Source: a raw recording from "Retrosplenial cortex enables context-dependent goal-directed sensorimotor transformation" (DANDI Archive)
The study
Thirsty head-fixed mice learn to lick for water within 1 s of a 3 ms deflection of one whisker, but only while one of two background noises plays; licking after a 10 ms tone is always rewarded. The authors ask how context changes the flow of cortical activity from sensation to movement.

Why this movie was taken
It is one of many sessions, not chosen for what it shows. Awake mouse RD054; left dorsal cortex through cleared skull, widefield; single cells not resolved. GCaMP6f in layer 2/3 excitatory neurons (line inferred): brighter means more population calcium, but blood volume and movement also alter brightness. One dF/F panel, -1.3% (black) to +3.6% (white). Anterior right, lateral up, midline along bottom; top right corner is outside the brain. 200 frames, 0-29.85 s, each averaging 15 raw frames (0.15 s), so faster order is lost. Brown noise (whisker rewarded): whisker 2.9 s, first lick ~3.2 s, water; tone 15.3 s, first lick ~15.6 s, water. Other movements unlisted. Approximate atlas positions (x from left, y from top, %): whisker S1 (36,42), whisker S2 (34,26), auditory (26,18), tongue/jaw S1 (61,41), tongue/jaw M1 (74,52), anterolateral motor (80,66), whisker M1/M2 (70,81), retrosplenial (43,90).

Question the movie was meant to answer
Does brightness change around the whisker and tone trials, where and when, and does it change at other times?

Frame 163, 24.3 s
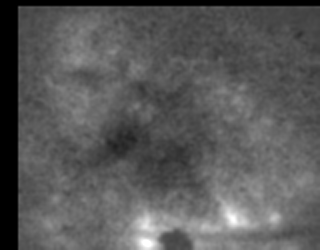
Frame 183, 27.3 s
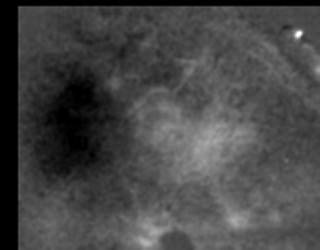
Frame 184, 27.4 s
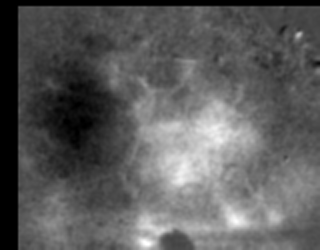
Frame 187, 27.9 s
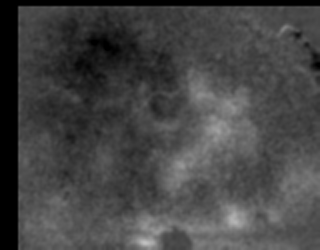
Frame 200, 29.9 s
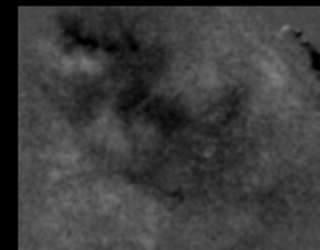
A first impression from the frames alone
A deep low shifts from posterior to lateral cortex, which then flares without a tone. Seen: probable visual cortex falls off the scale with a soft edge by 26.9-27.3 s. By 27.9-28.1 s it has partly recovered, while cortex around the auditory area and S2 is dark. That same lateral cortex is strongly bright at 28.9 s. Known: awake cortex can show slow fluctuations and brief pauses in population firing, and recovery from a pause can overshoot. Inference: a lull in firing may travel across areal borders and be followed by rebound firing about 1 s later. The limb burst occurs while the posterior low is still present, so the lull coexists with activity elsewhere and is not a global state. Delayed blood volume could shape part of the low, but it explains the later local flare less easily.

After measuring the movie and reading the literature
A dark patch, then an untriggered sideways flare
In one clip from one awake mouse the back of the cortex dimmed sharply for about half a second, dimness then appeared at the side of the brain, and that side patch flashed about a second later without a recorded tone; the first dip and the flash are probably nerve-cell activity, but tests did not support the idea that the dip travels or causes the flash.

Two tests this idea needs came out against it. Posterior lows are not followed by lateral lows more often than in time-shifted data in any of six movies. Lateral lows are followed by lateral flares in 16 of 40 cases in four GCaMP clips but in 10 of 19 in two GFP clips, so the rebound measure reflects slow fluctuation rather than firing. The decisive tests, a reference wavelength, unaveraged frames and electrodes, could not be run.

What is seen is real, once. Posterior cortex, probably visual, falls from about +0.5% to the display floor in 0.3 s, stays there from 26.85 to 27.15 s and has largely recovered by 27.75 s. The darkest region is then lateral, near the auditory area and whisker S2, until 28.05 s. That patch brightens to 3% at 28.95 s, over 13 s after the last recorded tone.

Are these stages calcium? For the first and last, probably. In movement-quiet frames, local falls as steep as the posterior one form 28, 43, 10 and 30 events in the four GCaMP clips and 2 and 1 in the two GFP clips; rises above 1.8% form ten events against none. The posterior fall carries no central vessel imprint, unlike the low at 5.1 s. The caution is that GFP is not quiet: with movement frames included, one GFP clip has ten equally steep falls and a larger rise than the flare, and GFP also shows deep soft lows. The posterior fall begins in quiet frames but reaches the floor in a flagged one.

The lateral dip is the weakest stage. It declines gradually after an earlier flare of the same tissue at 26.6 s, deepens in movement frames, and coincides with an emerging lateral vessel pattern. It may be decay or blood, so the apparent travel may be a lull fading while a separate dip deepens. At 0.15 s a frame, with a clipped core, these cannot be told apart.

Lateral flares do not need a lateral low: one at 1.5 s had none, and the one at 26.6 s preceded its low. The flare at 28.95 s has no recorded trigger, but an unlogged sound or facial movement is not excluded. The first reader is right that the lull was not global: sensorimotor cortex was bright at 27.45 s while posterior cortex was dark.

The source paper averages aligned trials and correlates pre-stimulus windows. Travelling and standing spontaneous patterns in awake mouse cortex are known (PMC10991327; also). This is one ordinary example; the cause of each stage and any link between them are untested.

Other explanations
1. Travelling lull with rebound firing, about 0.06. For: centroid path and kymograph in 1 event. Against: 0 of 6 movies show order above chance; rebound as common in GFP; of 10 lateral flares in the main clip only 3 have a z below or at -1.5 beforehand (-1.9, -1.5, -2.4), and the 1.5 s flare has none; the patch flared at 26.6 s before its own low.
2. Blood or movement for the lateral dip alone, about 0.5 for that stage. For: gradual fall, minimum about 1.2 s after the earlier flare, deepening in movement frames; a lateral vessel pattern reaches correlation 0.25-0.46 in frames 183-191 (99th percentile of frames 1-174: 0.24). Against: that pattern stays at 0.40 during the flare, so it may be an independent slow trend.
3. Blood or movement for the whole sequence, about 0.12. For: GFP lows and the GFP movement-frame events above. Against: the fall begins, and the flare occurs, in unflagged frames, faster and more local than nearly all quiet GFP changes.
4. Flare from an unlogged or self-made sound or facial movement, about 0.3 for that stage; not testable here (edge index only).
5. Wave rotating posterior, lateral, then orofacial, about 0.04: order of minima fits, but the third low follows a movement burst at 27.45 s.
Rivals 2 and 4 concern single stages and overlap with the best explanation.

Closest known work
Nearest: PMC10991327 (opened by keyword), cortex-wide calcium imaging in mice awake at rest, moving and anaesthetised; standing and travelling waves are prevalent. Same: moving spontaneous patterns across dorsal cortex. Differs: statistical wave modes. Left as new: only the particular posterior-low, lateral-low, lateral-flare order, seen once and not above chance.
PMC5328594 (opened): spontaneous motifs in awake GCaMP mice; thalamic spikes linked to wide cycles of inhibition and excitation, with long depression epochs. Differs: spike-triggered averages.
PMC9722264 (opened): slow waves with silent periods, mostly anterior to posterior, imaged mainly under anaesthesia.
PMC10592480 (opened): awake jRGECO with simultaneous haemodynamics; ongoing regional fluctuations at rest; a 1.5 s haemodynamic lag used.
PMC12119086 (opened): GFP signals of about 1% attributed to blood, comparable to activity sensors.
PMC11136495, PMC8385384, PMC5003860: seen only as search results.

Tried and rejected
High-passed posterior-lateral cross-correlation: no consistent lag across GCaMP clips; near-zero lag r = 0.90 in GFP clip PB191. Averages after lows: positive swing in all 6 movies including both GFP, so not evidence of rebound. Fall duration and fractional fall speed: GCaMP and GFP overlap. Raw fast falls and rises do not separate GFP from GCaMP, nor do residual ones cleanly unless movement frames are dropped. Vessel-template correlations in checks were wrong (2D arrays passed to corrcoef) and are replaced by a check. The site-frame counts in checks overlap in space and time, so distinct events from a check are used instead. Per-frame residual ROI values in a check were re-run with frame labels in a check.
Data handling: 15-frame averaging hides order below 0.15 s and can make a jump look gradual; display clipping hides the posterior core; subtracting a within-clip 25th percentile shifts zero per pixel but not timing; subtracting the field mean makes a local fall look larger when the rest brightens, as at 27.3-27.6 s; a 30 s excerpt gives each test little power. None would by itself create the raw 1.7% posterior fall or the 2.7% flare.

